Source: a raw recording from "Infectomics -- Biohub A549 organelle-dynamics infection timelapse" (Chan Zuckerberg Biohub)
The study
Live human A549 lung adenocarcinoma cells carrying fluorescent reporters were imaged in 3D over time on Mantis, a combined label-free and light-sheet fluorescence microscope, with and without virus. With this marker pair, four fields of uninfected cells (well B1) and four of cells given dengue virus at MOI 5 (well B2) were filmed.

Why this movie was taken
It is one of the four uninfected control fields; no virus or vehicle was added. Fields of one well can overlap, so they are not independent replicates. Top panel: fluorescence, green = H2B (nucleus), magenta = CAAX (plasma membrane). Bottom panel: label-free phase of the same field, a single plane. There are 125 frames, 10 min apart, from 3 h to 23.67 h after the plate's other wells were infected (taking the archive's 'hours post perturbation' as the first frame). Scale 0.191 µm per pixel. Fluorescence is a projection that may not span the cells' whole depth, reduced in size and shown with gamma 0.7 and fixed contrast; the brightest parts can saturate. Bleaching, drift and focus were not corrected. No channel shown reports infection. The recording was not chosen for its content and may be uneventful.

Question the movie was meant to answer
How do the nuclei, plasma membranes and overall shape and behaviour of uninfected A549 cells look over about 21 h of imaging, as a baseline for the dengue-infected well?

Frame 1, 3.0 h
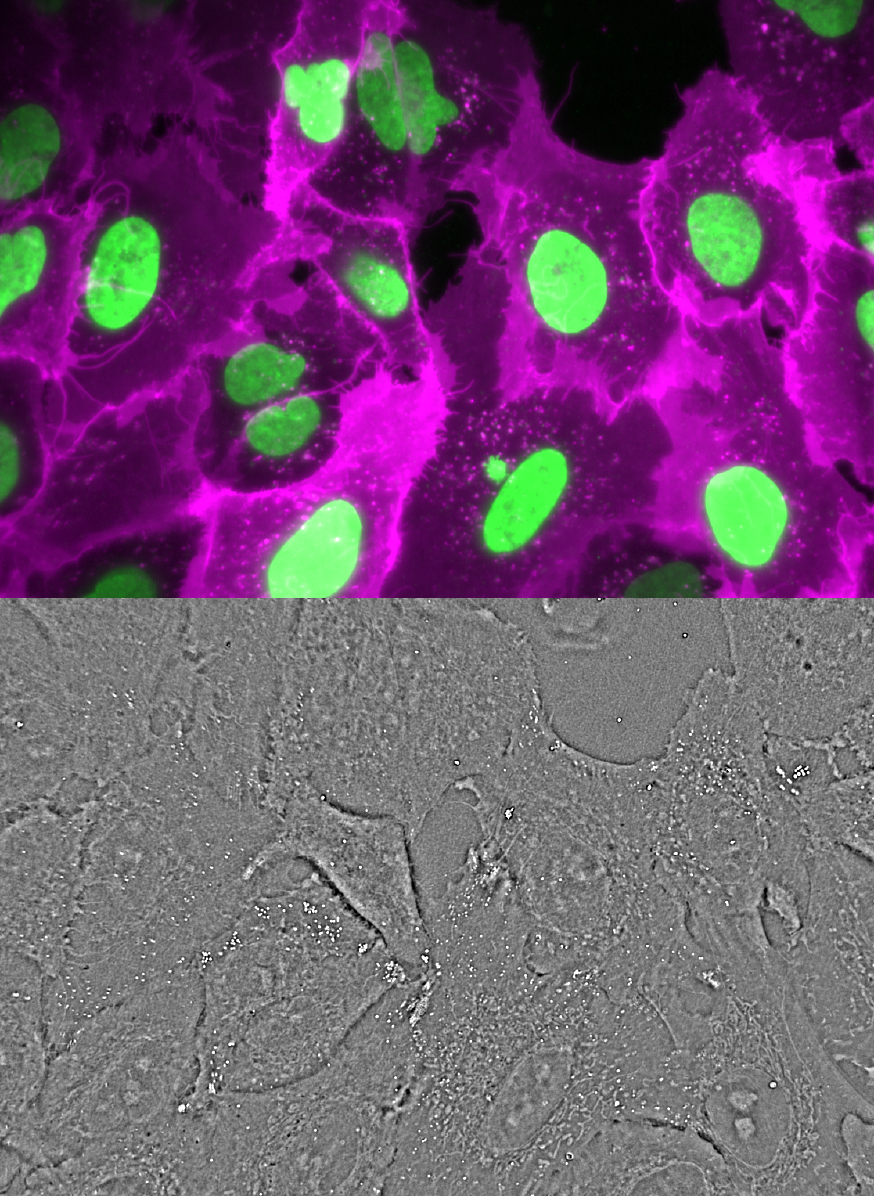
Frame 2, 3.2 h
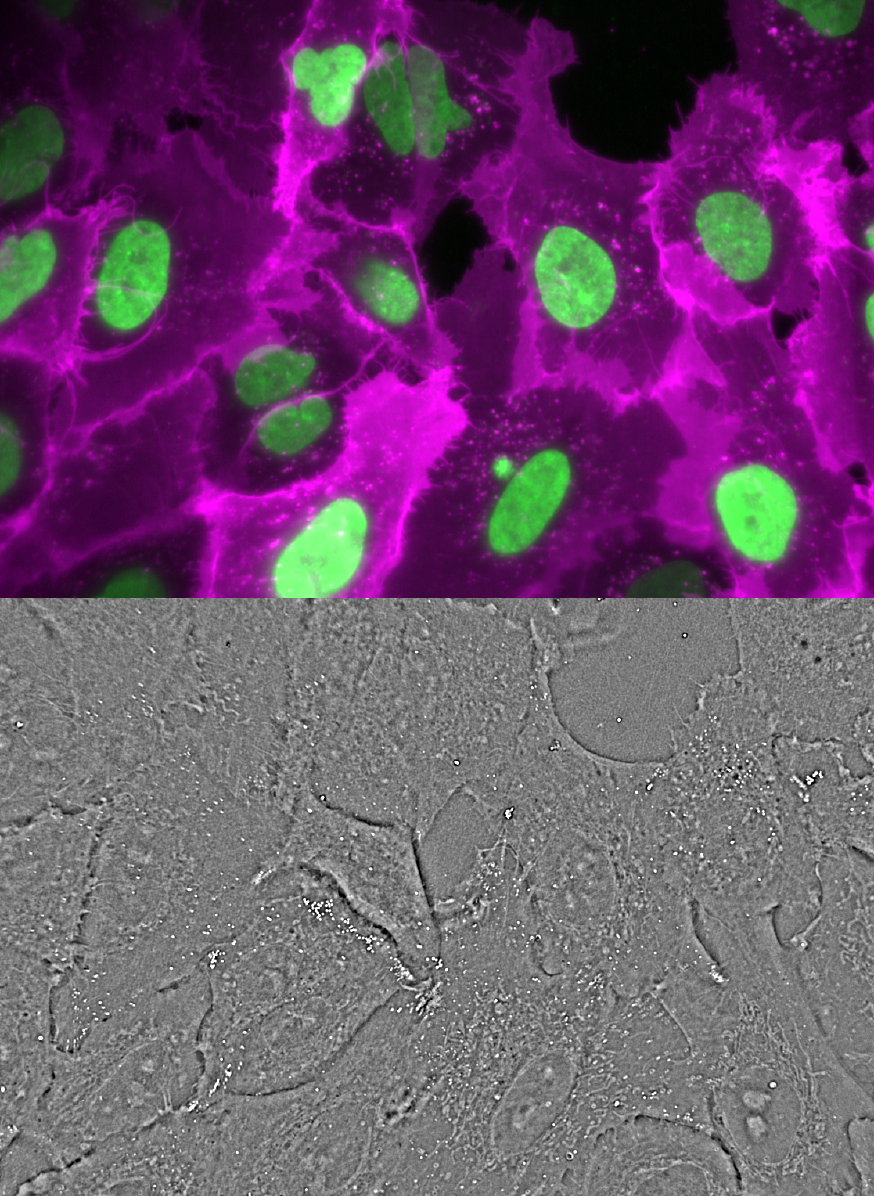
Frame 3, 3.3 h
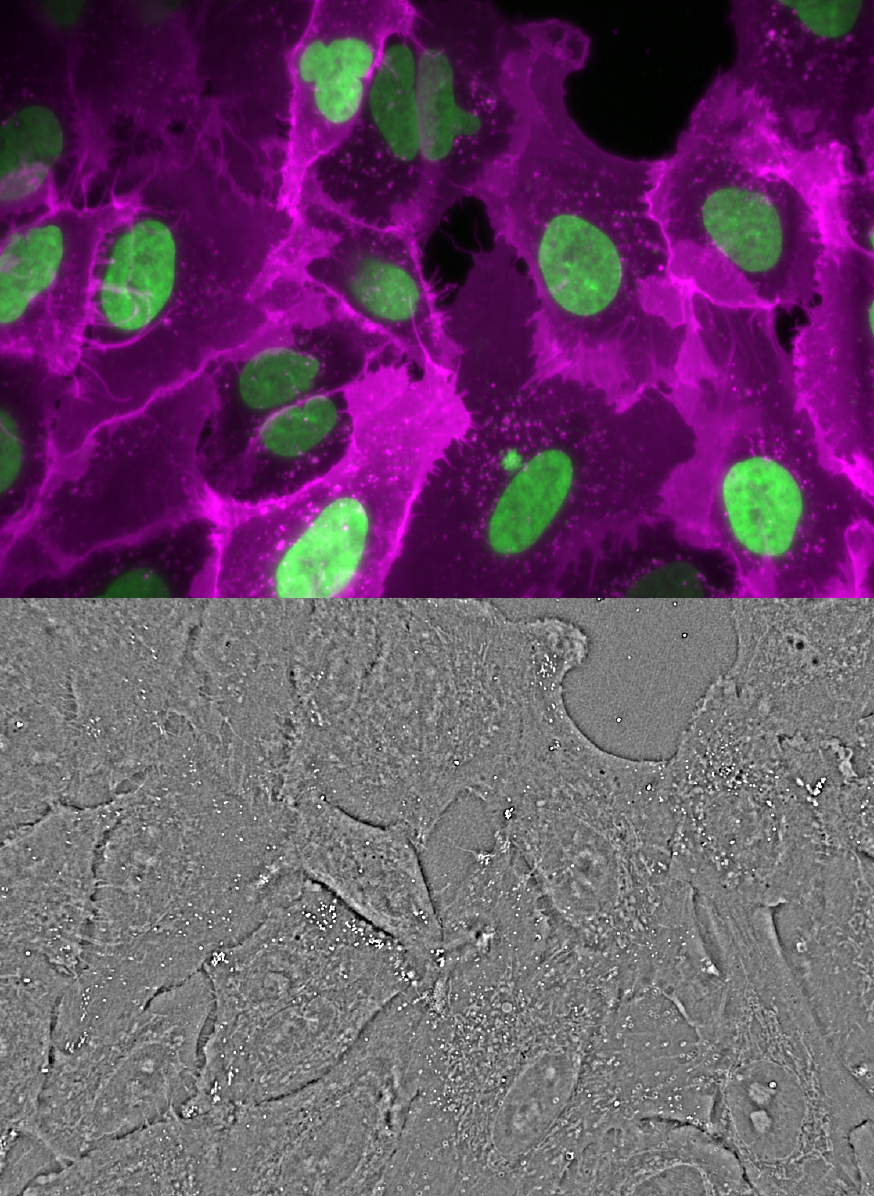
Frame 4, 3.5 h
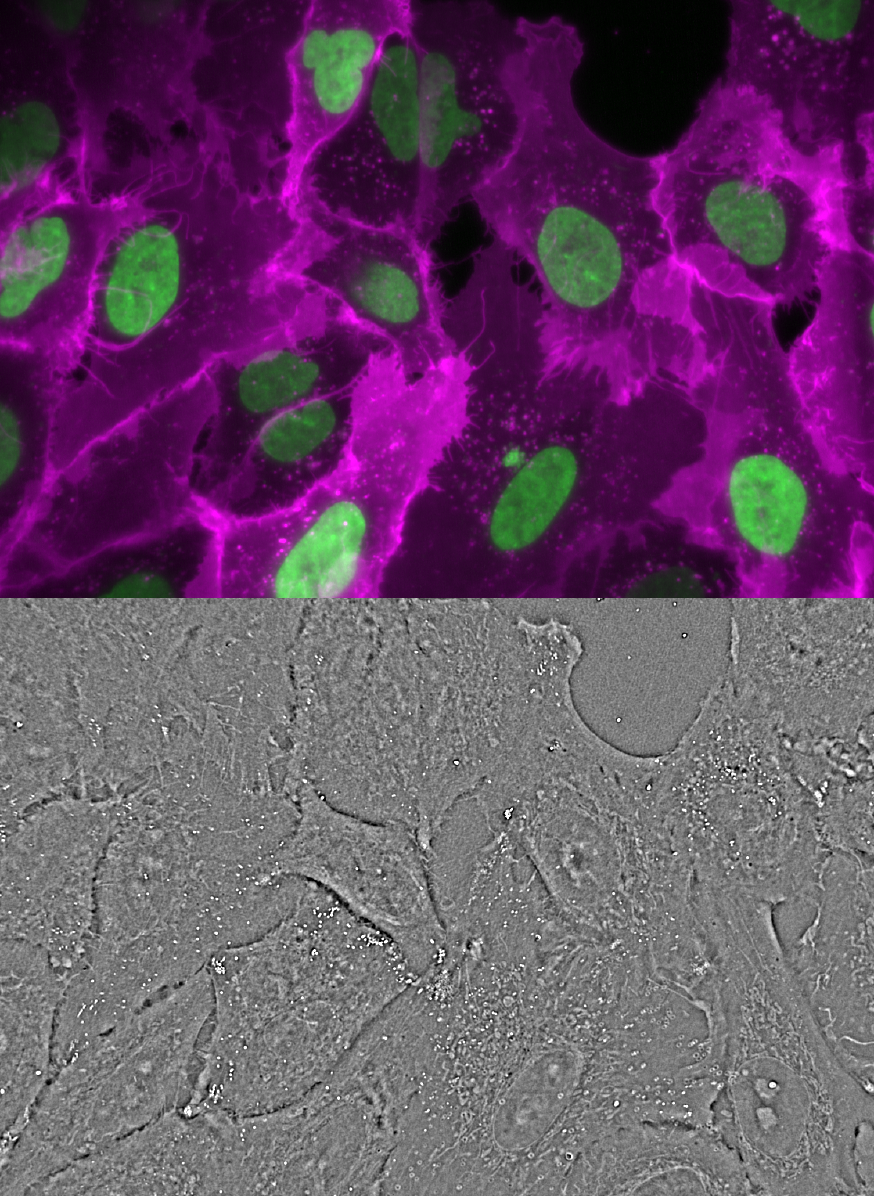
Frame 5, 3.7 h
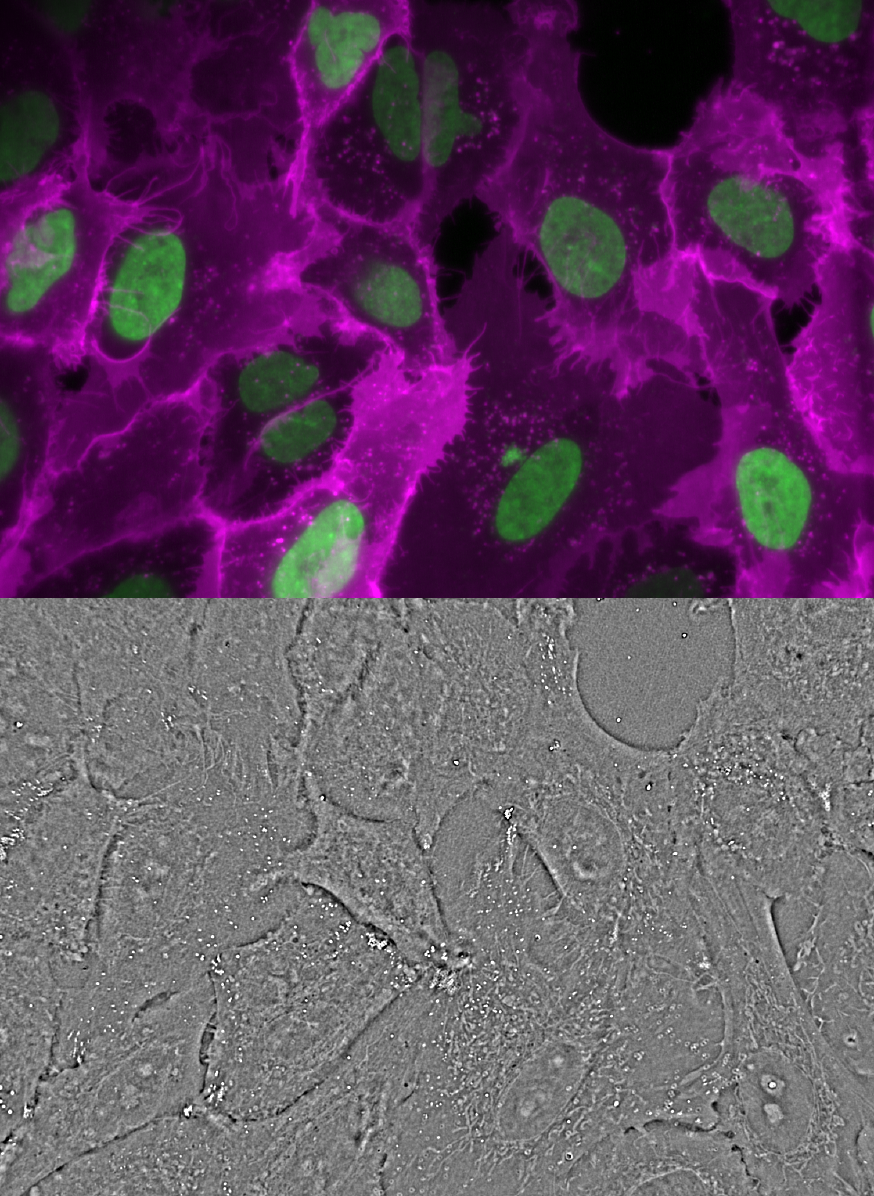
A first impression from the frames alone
A micronucleus-like H2B body appears to join the main nucleus during interphase. Seen: a small knobbly H2B body sits clear of the nucleus from 3.0 to 4.8 h. It abuts the nucleus at 5.3 h, is a small bright corner at 5.8-6.0 h, and is not distinguishable at 6.5 h or in later sheets. It dims together with its nucleus, which fits chromatin carrying the same reporter. Known: micronuclei are generally thought to persist, rupture or rejoin at the next mitosis, so interphase merging would be unusual. Inference: the nucleus turned and moved over the body, bringing about overlap, docking or true reincorporation. Overlap in projection is the simplest reading, but the body's failure to reappear over later hours makes this worth checking.

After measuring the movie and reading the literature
Small chromatin body fades at an interphase nucleus
In one uninfected lung cancer cell, a small extra clump of chromatin slid along the nucleus, met its edge and faded from view there over about two hours without cell division, but the flat movie cannot show whether it fused or only slipped above or below.

The test that would decide this finding could not be run: the movie is a projection, with no z-stack or nuclear-envelope marker. What follows is one event in one cell; whether the body fused is unknown.

Micronuclei are small chromatin bodies outside the main nucleus. Live studies report that most persist and that a minority rejoin a nucleus at division, so loss without division deserves a check.

The body is real. It is about 3.7 µm wide, brighter per pixel than its nucleus, without CAAX contrast, and holds about 7% of projected nuclear H2B while both dim roughly tenfold. That fits compact chromatin with the same reporter. The dip between it and the nucleus never reaches background, so a thin link is possible. It slides about 8 µm along the rim and meets the outline at 5.3-5.7 h.

The first reader put its loss at 6.5 h; that is too early. A bright, slightly bulging edge patch persists to about 7.2 h and broadens and fades by about 7.8-8 h. The fade is not perfectly clean. At frames 19-21 other nuclear texture is as bright as the patch, and at frames 33-36 some excess returns on that side, so a remnant is not excluded. No separate body was found later, but the search would miss one touching the rim and was by eye after frame 68. The nucleus stays intact during the loss, so this is interphase.

Could projection have produced it? Yes. I pasted the measured body onto the later nucleus. In-focus overlap at full brightness predicts a smoothed level near 1.8 if the projection takes maxima, or about 3 if it sums; 1.29-1.35 was seen at frames 30-32. That simple version fails. Under a maximum projection, weakly favoured by two overlapping nuclei, blur of 3 pixels alone would leave a slight excess, but blur with 25% dimming, or 50% dimming alone, hides the body. The archive warns that depth may be missing. Nuclear sharpness did not fall during the fade, so the move out of the slab would have to be local.

Overlap with partial loss of signal leads (about 50%). Merging (about 20%) is unproven; decompaction or degradation, and bud retraction, remain possible. The bud account sits badly with the sliding and the high H2B (abstract only).

No comparable body was seen in sampled frames of 5 other movies, so its fate cannot be generalised. The nearest paper opened, PMC7502055, reports reincorporation in mitosis; an interphase loss from view is what is left as new. Reslicing the 3D H2B stacks from 5 to 8 h would settle it.

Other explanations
1. True interphase merging (about 20%). For: contact at 5.3 h, dense patch in the rim with slight bulge at 6.7-7.2 h, broadening and fading by 8 h. Against: no z-stack or envelope marker; a ~7% gain in nuclear H2B is not measurable under strong bleaching and a probably max projection; the residual edge excess at f33-36 (0.56-0.59) may mean the body was still there; dispersal of dense chromatin in about 2 h would be unusual (established knowledge).

2. Decompaction, rupture or autophagic loss of the body while overlapping (about 15%). For: gradual loss of level. Against: flux share steady near 7% until contact, and loss coincides with contact.

3. Retraction of a nuclear bud on an unresolved stalk (about 12%). For: the dip never reaches background (0.39-0.47). Against: about 8 µm of sliding along the rim; the body is brighter in H2B than the nucleus, while blebs are reported H2B-poor (PMC13060922, abstract only).

4. Debris, bleed-through or repeated frames (<3%): no CAAX contrast, shared dimming, no near-duplicate frames.

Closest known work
Nearest opened: PMC7502055 (passages). H2B-GFP HeLa followed up to 96 h; most micronuclei persist, a minority reincorporate during mitosis, judged by counts before and after mitosis. Same: live H2B and micronuclear fate. Left as new here: one loss from view in interphase, in A549, not shown to be fusion.
PMC9968706 (passages): persistence 74.7-88.9%, reincorporation 10.8-24.3% (during mitosis), degradation 0.1-4%.
PMC6051344 (passages): photoswitched micronuclei, RPE-1, 29% reincorporated through division.
PMC6679434 (passages): kinetochore-positive micronuclei reincorporate in mitosis.
PMC2851613 (passages): micronuclei stable up to one cell cycle; interphase buds rarely become micronuclei, the opposite direction.
PMC3206950 (passages): interphase budding with thin chromatin stalks; no return in the passages read.
PMC10837050 (opened): nothing on interphase fusion in the passages returned.
PMC13060922 (not opened; abstract): H2B decreased in blebs.
No interphase micronucleus-nucleus fusion in human cells was found; not an exhaustive search.

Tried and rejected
The first local-maximum tracker drifted to nuclear texture after contact and was replaced by a fitted-ellipse residual. Left-versus-right integrated excess was unstable (f30: 190 against 291; f36: 544 against 267), so it shows neither conservation nor complete loss. Summed-H2B conservation was abandoned because of bleaching and the probable max projection. The overlap cases were only weakly informative on projection type: a CAAX strand crosses one and the other shows a slightly brighter overlap. A second knobbly patch at main frame 8 (725,520) was clear in one sampled frame only, nature unsettled, not counted. Shell-search rises after frame 68 reflect a loosening tracker, cell rounding and specks at or outside the membrane.

